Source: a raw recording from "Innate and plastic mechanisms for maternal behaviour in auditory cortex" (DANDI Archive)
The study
Isolated mouse pups emit ultrasonic distress calls, and virgin females can come to retrieve them while co-housed with a mother and litter. The authors imaged excitatory or inhibitory neurons in female auditory cortex during tones, recorded pup calls and calls made faster or slower, to ask what is innate and what depends on experience and oxytocin.

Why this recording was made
It is one of a series following mouse NV43 (C57BL/6 virgin, co-housed, tested for retrieval every 12 h), here still classed as naive, 24 h before her first retrieval. Two-photon imaging in vivo of a calcium indicator (type not recorded) in excitatory neurons; a cell brightens as calcium rises with firing. One grey panel. Pup calls with altered inter-syllable intervals were played, but sound times are not stored, so no brightening can be tied to a call. About 3.9 frames per s; 59 s excerpt (raw frames 325-558 of 1220). Running mean of 3 frames (0.8 s), light smoothing, fixed contrast; no motion or bleaching correction. Scale and depth are not recorded; the picture may be rotated or mirrored. The excerpt was not chosen for its content and may be uneventful.

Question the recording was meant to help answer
How do excitatory neurons in auditory cortex respond to pup calls of different tempo at this stage of co-housing?

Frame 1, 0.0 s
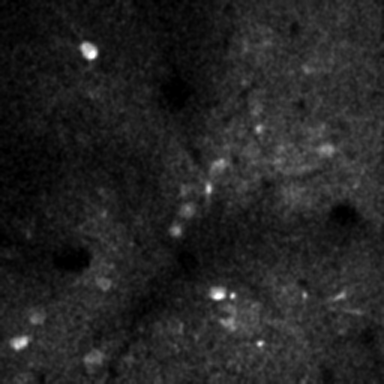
Excitatory neurons of the auditory cortex make up this tissue, in a virgin female who has lived with a mother and litter but is still 24 h from her first retrieval. Sound reaches these cells through thalamic and local cortical synapses. When a cell spikes, calcium enters through voltage-gated channels and the indicator brightens, usually fading over a second or more; inhibitory neurons, unlabelled here, help limit when and how long it fires. Pup calls repeat at a characteristic rhythm, so altering the gaps between syllables tests whether these neurons are tuned to that tempo before retrieval begins.

At this moment only a few cell bodies stand out from a dim haze that is probably neuropil, the mesh of labelled dendrites and axons, so strong activity looks sparse. The few very bright, compact cells may be firing, recovering from firing, or simply have high resting calcium or heavy indicator expression; a single frame cannot separate these. Several fainter round bodies probably have low calcium, weak expression or lie partly out of focus, while small spots and short streaks are probably dendrites or axons crossing the plane. Rounded dark gaps and a dark band are probably blood vessels, which lack indicator and shade tissue beneath them.

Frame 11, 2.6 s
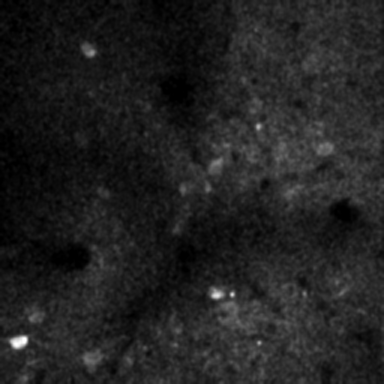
Several excitatory neurons are coming down from firing that probably began before the excerpt. The isolated bright cell dims steadily over 2.6 s while keeping its compact outline, losing half its signal in about 1.5 s. This fits pumps and exchangers clearing calcium, and the indicator releasing it, with little new spiking to replace it. In the central row of small bodies, the two lowest fade from the first frame, while the brightest holds for about half a second and then falls more slowly, so the cells do not decline in lockstep. That argues against a purely field-wide cause, although the tissue slides slightly during the first second and could contribute where processes are thin.

The very bright cell near the lower-left edge does the opposite: it brightens by roughly a third to a peak near 2.3 s, so it is probably still spiking. Neighbours thus differ in activity, but whether a call caused any of this firing cannot be told.

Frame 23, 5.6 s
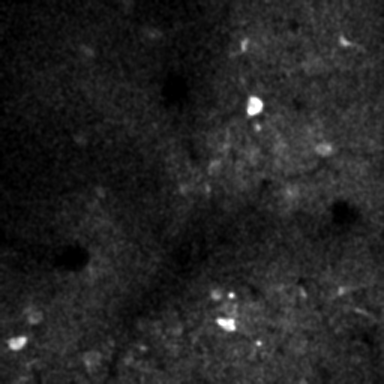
Two excitatory neurons begin firing hard within about half a second of each other, while cells active earlier keep recovering. Near the upper centre, a neuron previously visible only as a faint ring becomes a bright ring by 4.1 s and is saturated by 4.6 s. Its darker centre, probably the nucleus with little indicator, begins to reappear by 5.6 s, so calcium is starting to fall. This fast rise and slower decline suggests a burst of spikes. A thin process, probably a dendrite, lights up with the soma. The second cell, the lower of two touching bodies in the lower tissue (the lower pair), starts slightly earlier, near 3.8 s, and climbs through 5.6 s, so it is probably still firing. Their close onset could reflect shared input or chance.

Compact spots beside and below the pair brighten together with thin processes to their right, peaking near 4 s, before either soma peaks. Rising as one, they are probably branches of a single neuron whose soma lies outside the plane. Two more segments near the top appear only at 5.6 s. The tissue slides slightly after about 5 s, too little to produce such large local rises. Activity is therefore sparse and staggered.

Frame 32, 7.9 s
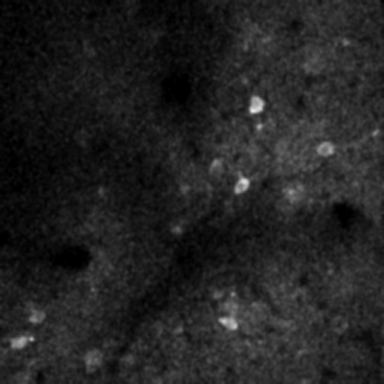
A new excitatory neuron fires as the two earlier bursters recover, so activity passes to a different cell instead of building up across the population. The newcomer, beside the dark vessel-like band, is indistinct at 7.2 s but by 7.7 s is a bright ring with a short process, probably the base of a dendrite, and it brightens slightly more by 7.9 s. Such a rapid rise suggests a burst of spikes. The tissue is sliding back after its earlier shift and outlines sharpen in the neuron to its upper right, so a small focus change may contribute.

The upper burster dims gradually but remains bright over 2 s after saturating, suggesting slow calcium clearance and indicator unbinding, or some continued spiking. The lower pair member also dims, mostly after 6.7 s. The lower-left neuron fades too, which favours earlier firing over constant heavy expression. The branches to the right of the pair give a second, weaker rise near 6 s along with the compact spots, then largely disappear with the upper processes, consistent with brief activity.

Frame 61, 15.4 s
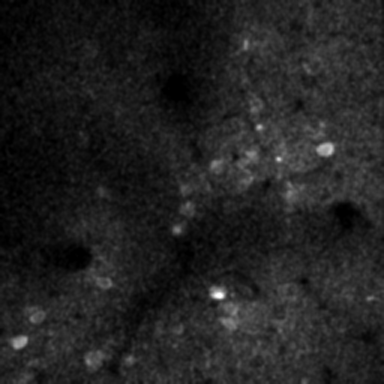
Activity keeps moving between excitatory neurons, and two now show sustained or renewed activity rather than a single burst. The neuron at the far right of the upper group brightens gradually from 7.9 to 11.8 s and stays bright to 15.4 s, its dim centre becoming less distinct. This slow climb suggests repeated spiking that adds calcium faster than the cell clears it. The lower-left neuron, which had been fading, rises twice, near 10.2 s and more strongly near 11.8 s, then dims, strengthening the case for firing over heavy expression alone; a small tissue slide near 9 s may deepen the dip before it.

Other responses are brief. The cell beside the vessel-like band loses about half its rise by 9.2 s, while a neighbour to its right peaks at 8.7 s, and an upper-central neuron with visible processes flares at 13.6 s. The branch group near the lower pair lights up again at 10.0 s. The upper burster fades to a faint ring. By 15.4 s a cell above the lower pair is very bright, though it was dim at 14.1 s, so it has just burst. A process near the top brightens at 11.8 and again near 14.1 s, hinting at repeated input or spiking, but no call rhythm can be inferred.

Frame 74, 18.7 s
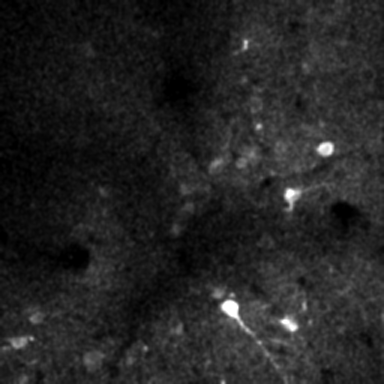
Three excitatory neurons begin firing strongly almost together, and the neuropil around them brightens with them. The upper member of the lower pair and the neuron below the far-right active cell brighten only slightly by 18.2 s. By 18.7 s both are intensely bright, and so is a third neuron to the right of the pair. The haze across the lower tissue is up by about an eighth over the same half second while the upper tissue barely changes, which points to locally shared input, perhaps thalamic or local, rather than chance alignment of three cells. Arousal remains possible, and no call can be assigned.

The pair member also lights up along a long, tapering process, probably a dendrite carrying calcium from back-propagating spikes. In the preceding seconds, the cell above the pair faded, fitting a finished burst; the branch group near the pair gave another brief transient at 16.6–16.9 s; and the far-right neuron climbed to its strongest peak at 17.7 s, suggesting renewed spiking. The lower-left neuron dims, probably as its own activity ends.

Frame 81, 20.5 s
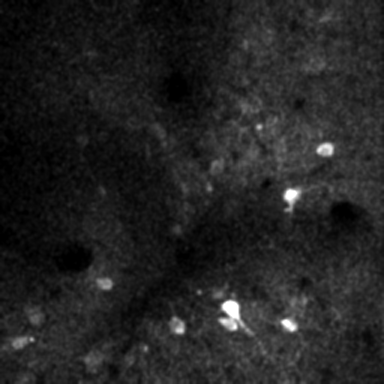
Firing recruits more excitatory neurons while the three strongly active cells remain bright, and the surrounding neuropil swells and ebbs with the wave. The haze in the lower tissue peaks near 19.2 s, about a quarter above its usual level, and is falling by 20.0 s; the upper tissue changes by only a few percent, so this is a local rise in activity rather than a field-wide or optical change. In mouse visual cortex, neuropil signal reflects many processes pooled together (PMC5519560), so many axons and dendrites here are probably active at once.

Within that wave, cells join in steps. The neuron beside the left vessel-like gap emerges as a ring at 19.2 s, peaks near 20.0 s and is dimming by 20.5 s, consistent with a short burst. A cell left of the lower pair climbs more gradually from 18.9 s, along with a thin process. The lower pair member brightens only at 20.2–20.5 s, about 1.5 s after its partner, too late for direct synaptic relay alone.

The saturated neuron's long dendrite fades from its far end while the soma stays bright. Calcium signals rise and fall faster in dendrites than in somata (PMC6974354), so spiking has probably slackened. The far-right neuron also dims, its darker centre returning.

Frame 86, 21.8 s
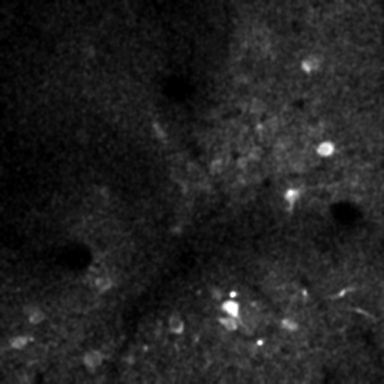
Firing winds down in most of the recently recruited cell bodies while a set of thin branches and another soma become active, so the activity has changed membership rather than stopped. The cell right of the lower pair and the one below the far-right neuron dim steadily, and the cell left of the pair returns to a ring, consistent with calcium clearance. The upper pair member stays near saturation although its dendrite has almost vanished, while its partner peaks at 20.7 s and is already fading, so its burst was short.

Two compact spots near the pair brighten from about 21.0 s, alongside thin processes to their right. They are too small for somata, and the same set rose together near 4, 10 and 16.6 s. Branches of one cortical neuron share nearly all their calcium transients, with correlations near 0.9 in visual cortex (PMC6974354), so these are probably dendrites of a single neuron centred at another depth. A neuron in the upper right emerges at 21.5 s and brightens further, while the far-right neuron's centre fills again, suggesting renewed spiking.

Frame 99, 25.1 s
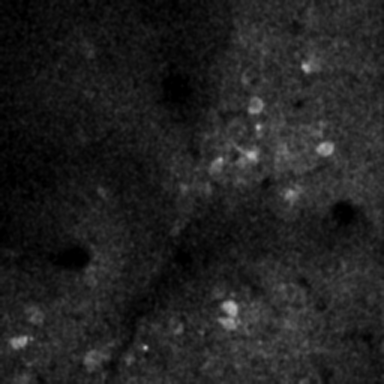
Most firing subsides in the lower group while a loose cluster of excitatory neurons in the upper-central tissue begins to activate. From 24.6 to 25.1 s, one soma brightens sharply along with a thin process, probably a dendrite, and a neuron above it becomes a clear ring; a cell to their left rises slightly earlier. Their close timing suggests shared input or local recruitment. The tissue holds still over this interval, so movement is an unlikely cause.

Below, recovery is graded. The thin branches are almost gone by 22.8 s and the compact spots fade over roughly 1–3 s; thicker segments clearing calcium more slowly could explain the difference within one parent cell. The upper pair member leaves saturation but stays bright, while the lower member gives another small rise near 24.6 s, so it fires again as its partner recovers. The neuron below the far-right cell dims with its process, and the far-right cell regains its darker centre. The lower-left neuron brightens modestly from about 23 s, suggesting renewed spiking.

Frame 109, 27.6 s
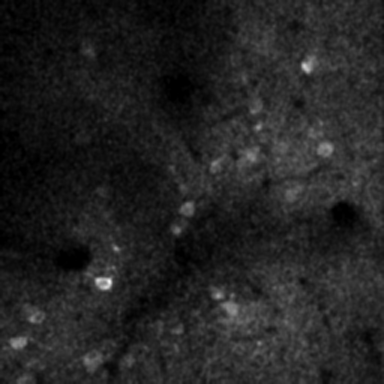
Firing moves from the upper-central cluster to scattered excitatory neurons on the left and lower side of the tissue. The neuron beside the left vessel-like gap, probably the one that burst near 20 s, is a faint ring at 27.1 s and intensely bright by 27.6 s, suggesting a renewed burst. Small spots beside it light up too and may be its dendrite. Two cells along the dark band join in, the lower rising weakly from 26.4 s and the upper from about 27.1 s, while the cell above the lower pair brightens by 27.6 s. These close onsets suggest shared input, although changed outlines leave room for a small depth shift.

The upper-central soma peaks at 25.6 s and then declines, its process fading sooner, so that cluster's activation was short. The upper-right neuron fires again near 26.4 s and stays bright. Both members of the lower pair keep dimming, consistent with calcium clearance.

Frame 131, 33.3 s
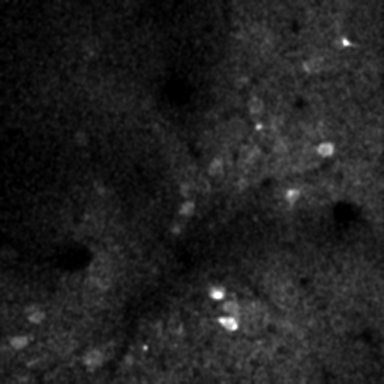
Excitatory neurons lying side by side follow different firing patterns, while a pulse of neuropil activity sweeps the whole field between two of their episodes. Near 29.7 s the haze rises by about a tenth in every part of the tissue within a second and is gone by 31 s, while the vessel-like gaps stay dark. This suggests broadly shared input or a brief change in brain state, although sound cannot be separated from arousal.

The cell above the lower pair stays active throughout, with a slight dip near 29.7 s and a new rise by 30.7 s, so repeated spiking rather than slow clearance sustains it. The lower pair member peaks at 28.7 s, is a dim ring by 30.5 s, and climbs again from 32.8 s to intense brightness at 33.3 s. The upper pair member stays dim between them, so even immediate neighbours are not recruited as a unit; differences in drive, excitability or inhibition could explain this.

The neuron beside the left vessel-like gap fires a second time, peaking near 30.5 s, then fades with the nearby spots. The nearer spot repeats both of its peaks, which supports it being a dendrite of this cell. The far-right neuron brightens from about 28 s, the one below it from about 30.7 s, and a compact process in the upper right from 32 s. With no sound times, none of these intervals can be read as call tempo.

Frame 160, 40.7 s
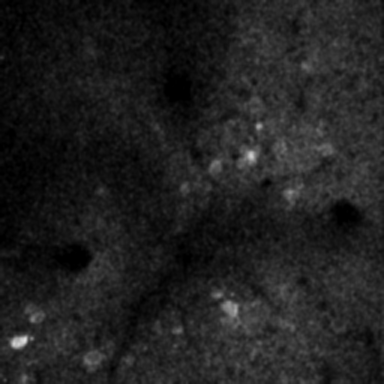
Firing shifts from the cells around the lower pair to the lower-left and upper-central excitatory neurons, with a brief dendritic event in between. The lower pair member peaks near 34.6 s and fades over about 5 s, while the cell above the pair dims alongside it, so the drive sustaining both has probably ended. The upper member brightens modestly only from about 38.9 s, again out of step with its partner.

Near 36.6 s the compact spots around the pair and the thin processes to their right light up together, and most are gone or faint by 38.1 s. This is at least the fifth time the same set has risen and fallen as one, with the tissue holding still, so one parent neuron lying mostly outside the plane is now the likeliest explanation.

At 36.9 s an upper-central neuron also lights up with short radiating processes, probably dendrites. It dips near 37.9 s and peaks again at 38.9 s, which suggests a second bout of spiking. The lower-left neuron jumps to saturation at 37.9 s, suggesting a strong burst, and is dimming by 40.7 s. The far-right neuron fades, mostly after 38.4 s.

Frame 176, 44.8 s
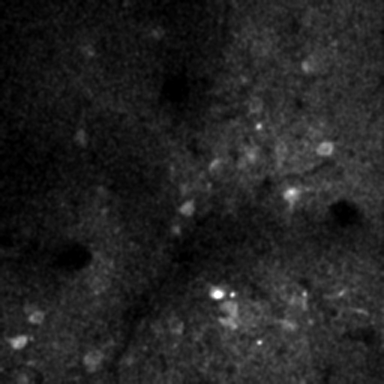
Excitatory neurons around the lower pair fire again, and a recurring set of branches joins them at the end. The cell above the pair rises from 41.5 s, is very bright by 42.0 s, dims by 43.5 s and rebounds by 44.0 s, which suggests two bouts of spiking about 2 s apart. A central-row cell beside the dark band follows the same two bouts, as it followed this cell's long active period near 28–33 s, so the two probably share input although they lie apart. The lower pair member fires with the first bout, peaking near 42.5 s, but does not join the second. The upper member stays dim throughout, so local drive again reaches neighbours unequally.

By 44.8 s the compact spots beside and below the pair and the thin processes to their right light up abruptly, all faint or absent at 44.0 s. The same set has now risen together at least six times, as branches of one neuron would. The neuron below the far-right cell brightens along with its short processes at the same time, as somatic spiking would produce. The far-right neuron climbs gradually to 44.0 s, while the upper-central and lower-left cells recover.

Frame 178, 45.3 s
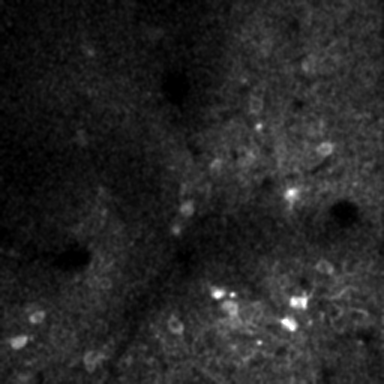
Two neighbouring excitatory neurons to the right of the lower pair fire hard together as a wave of activity rises in the tissue around them. Both are faint at 44.5 s, brighter at 44.8 and 45.1 s and intensely bright by 45.3 s. The upper one shows a short process, probably a dendrite. Over the same half second the neuropil of the lower tissue climbs to about a fifth above its usual level, bringing out many fine processes, while other regions rise by a few percent at most. Averaging across frames blurs the onsets, so the order of the two cells cannot be resolved.

A neuron above them and another left of the pair emerge as clearer rings. The lower right-hand neuron, the cell left of the pair and the neuron below the far-right cell also fired during the wave near 19 s, so the same local group is probably being recruited again by shared input. Fine texture elsewhere in the field keeps its place, which makes a depth shift an unlikely main cause. The branch group near the pair peaks at 45.1 s. The lower pair member continues the decline that began near 42.5 s, and the cell above the pair dims slightly, so neighbours again differ.

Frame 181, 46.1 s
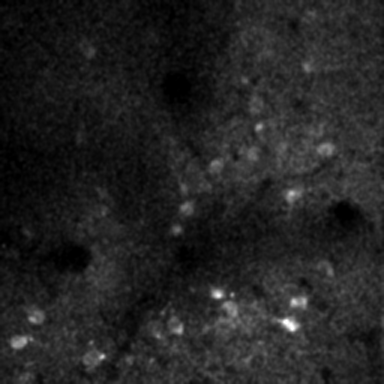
The two neurons that burst together now separate as the local wave subsides: the upper one is already recovering while the lower stays saturated. The upper cell holds through 45.6 s, then dims clearly by 46.1 s and loses its short process, consistent with calcium clearance after spiking slackens; its signal halves in about 0.8 s. The lower cell keeps a tapering process on the side facing the pair, probably a dendrite, so it may still be spiking, although saturation could hide an early decline. A shared onset therefore need not mean an equally long response.

The fine processes to their right and the compact spots near the pair fade over the same 0.8 s, the neuron below the far-right cell dims with its process, and the neuropil of the lower tissue loses more than half of its rise. Such joint decay fits an ending volley of input, with thin branches clearing fastest. The cell left of the pair still brightens slightly, as it lagged behind its neighbours near 19–20 s too. The tissue stays in place, so these changes probably reflect activity more than movement.

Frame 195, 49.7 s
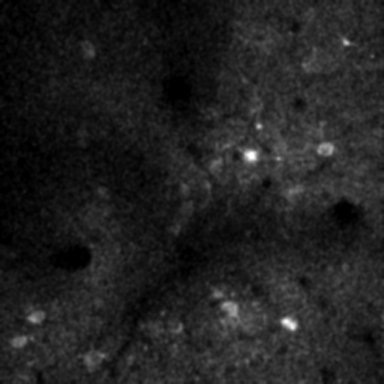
Firing restarts in the lower group, then appears about a second later in the upper-central tissue. The upper pair member is dim at 46.6 s but saturated by 47.4 s, and its long, tapering dendrite lights up again as it did at 18.7 s. That recurrence identifies the process as belonging to this cell and supports a true burst with back-propagating spikes. The dendrite shortens toward the soma by 47.9 s and is almost gone by 49.2 s, while the soma fades later, again fitting faster clearance in thin branches.

The neuropil of the lower tissue rises a second time, peaking at 47.4 s about 15% above its usual level, so this burst rides on a new wave of local activity. The lower of the two right-hand neurons dims slightly by 46.6 s, then brightens by 47.4 s, so renewed spiking, not only slow clearance, probably sustains it; its partner stays dim. A ring-shaped neuron further right, already lit at 45.6 s, flares again and fades within about a second. The branch group near the pair does not follow this wave, so not every process there is recruited.

An upper-central neuron saturates with a short process at 48.4 s, when the isolated cell that was bright at the start fires weakly. The lag is too long for direct synaptic relay alone, so later input is likelier. The central row fades gradually.

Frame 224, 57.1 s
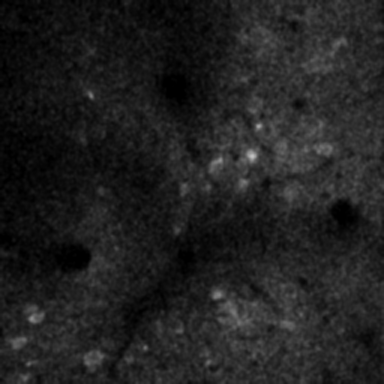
A mild pulse of neuropil activity spreads through the whole field near 51.2 s, a few separated excitatory neurons then fire one after another, and the network quiets. The haze rises by 5–10% everywhere, with a thin process beside the upper vessel-like gap, and falls back by 52.7 s. Broad input or a change in brain state could produce this.

The right-hand lower neuron brightens again from about 52.0 s, the cell above the lower pair from about 52.5 s, and the neuron just below the bright upper-central cell from about 53.0 s, together with a small cell beside the dark band that rises more weakly. The third, the same neuron that burst near 8 s, becomes an intense ring with a short process, probably a dendrite. Their staggered onsets over about a second suggest spread or successive inputs rather than one synchronous volley. The tissue holds still, so a depth shift is an unlikely cause.

Recovery differs between cells. The cell above the pair is already dimming at 54.5 s, while the ringed neuron stays bright to about 54.8 s and then fades by 57.1 s. The upper-central cell dims until about 53.3 s and peaks again at 55.0 s, so it probably spiked again. The lower pair member gives only a small rise near 56 s. By 57.1 s most somata are dim, consistent with calcium clearance. Whether calls drove any of this remains unknown.

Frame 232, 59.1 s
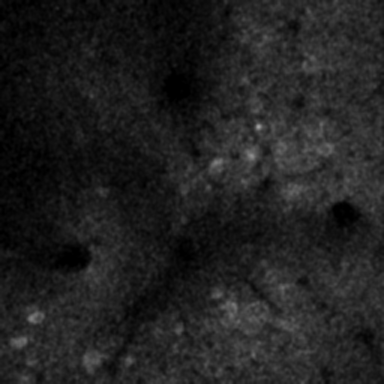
The excitatory network stays quiet for these last 2 s: no cell body shows a new burst, and the neurons active near 53–55 s continue toward rest. The cell above the lower pair and the upper-central neuron keep dimming, consistent with calcium clearance without renewed spiking, while the right-hand lower neuron is already near its resting level. This pause shows that the population can fall largely silent between its staggered bouts, whether from weak input, inhibition or simply chance.

In the central row, the brightest body drops mainly between 56.8 and 57.6 s and then levels off, and a thin process in the upper right fades by 57.9 s, so spiking has probably ended there. A vessel-like slit beside the lower group sharpens, but the tissue stays in place, so at most a slight depth change contributes. Two lower-left cells hold steady at a modest level; their lasting brightness suggests heavy expression or high resting calcium, and one of them fired strongly above this level earlier.

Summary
Excitatory neurons in auditory cortex receive sound-driven and local input. Spiking lets calcium in, the indicator brightens, and the signal fades as calcium is cleared and the indicator releases it. Here somatic activity was sparse and staggered, with few neurons strongly bright at once. One isolated bright cell was already recovering at 0–2.6 s. Two neurons fired near 4.6 s, and near 15 s the cell above the lower pair was very active. Three neurons fired almost together at 18.7 s, others joined by 20.5 s, and the neuropil around them rose by about a quarter. The neuron beside the left vessel-like gap burst at 27.6 s, and the neuropil of the whole field brightened briefly near 29.7 s. Two neighbours right of the lower pair were intensely bright at 45.3 s and the upper pair member at 47.4 s, each within another local neuropil wave. After a mild field-wide rise near 51.2 s, separated neurons fired in turn by 53.5 s. Most somata were dim by 57–59 s. Some cells gave brief transients and others stayed active for seconds, probably through repeated spiking. Sideways tissue movement was small and mostly confined to 0–1 and 5–9 s; a slight change in depth cannot be excluded.

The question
This movie does not answer it. Sound times and tempos are missing, so none of the bursts or neuropil waves can be assigned to a call, to its tempo or to spontaneous activity. The frames at 15.4, 27.6 and 45.3 s show that excitatory neurons are active in sparse, changing groups before first retrieval, and the frame at 59.1 s shows a quiet interval. That is background for the question, not evidence of tuning. The slow signal and 0.8 s averaging would blur inter-syllable timing, although total response size could still be compared between tempos. One naive excerpt also cannot show what co-housing changed. An answer needs stimulus logs, motion correction and repeated trials.

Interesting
The lower tissue activated as a local group near 19 and 45–47 s: neuropil rose 15–25% there, and several of the same neurons fired. I am confident that the waves are local and not movement, less so about their cause; call playback, a brain-state change or spontaneous events all fit. Stimulus logs, silent recordings and pupil tracking would separate these.

The cell above the lower pair began strong bouts near 15, 27, 41.5 and 52.5 s, roughly 11–14 s apart, and a central-row cell followed the middle two closely. This could reflect spaced stimuli, a slow brain-state cycle or chance. Confidence is low with four onsets; the same records would test it.

Compact spots and thin processes near the lower pair rose together at about 4, 10, 17, 22, 37 and 45 s, as branches of one neuron do in visual cortex (PMC6974354). I am fairly confident they share a parent cell outside the plane; a depth stack could trace it. The upper pair member's long dendrite likewise brightened with its soma at 18.7 and 47.4 s, then faded first, probably through back-propagating spikes and faster dendritic clearance.

The two members of the lower pair repeatedly fired out of step: the lower was active near 28.7 and 33.3 s while the upper stayed dim. Neighbours may therefore receive different input or inhibition. I am confident that their activity differs, but not why; tuning measurements and paired recordings, with local inhibition manipulated, could distinguish the causes.

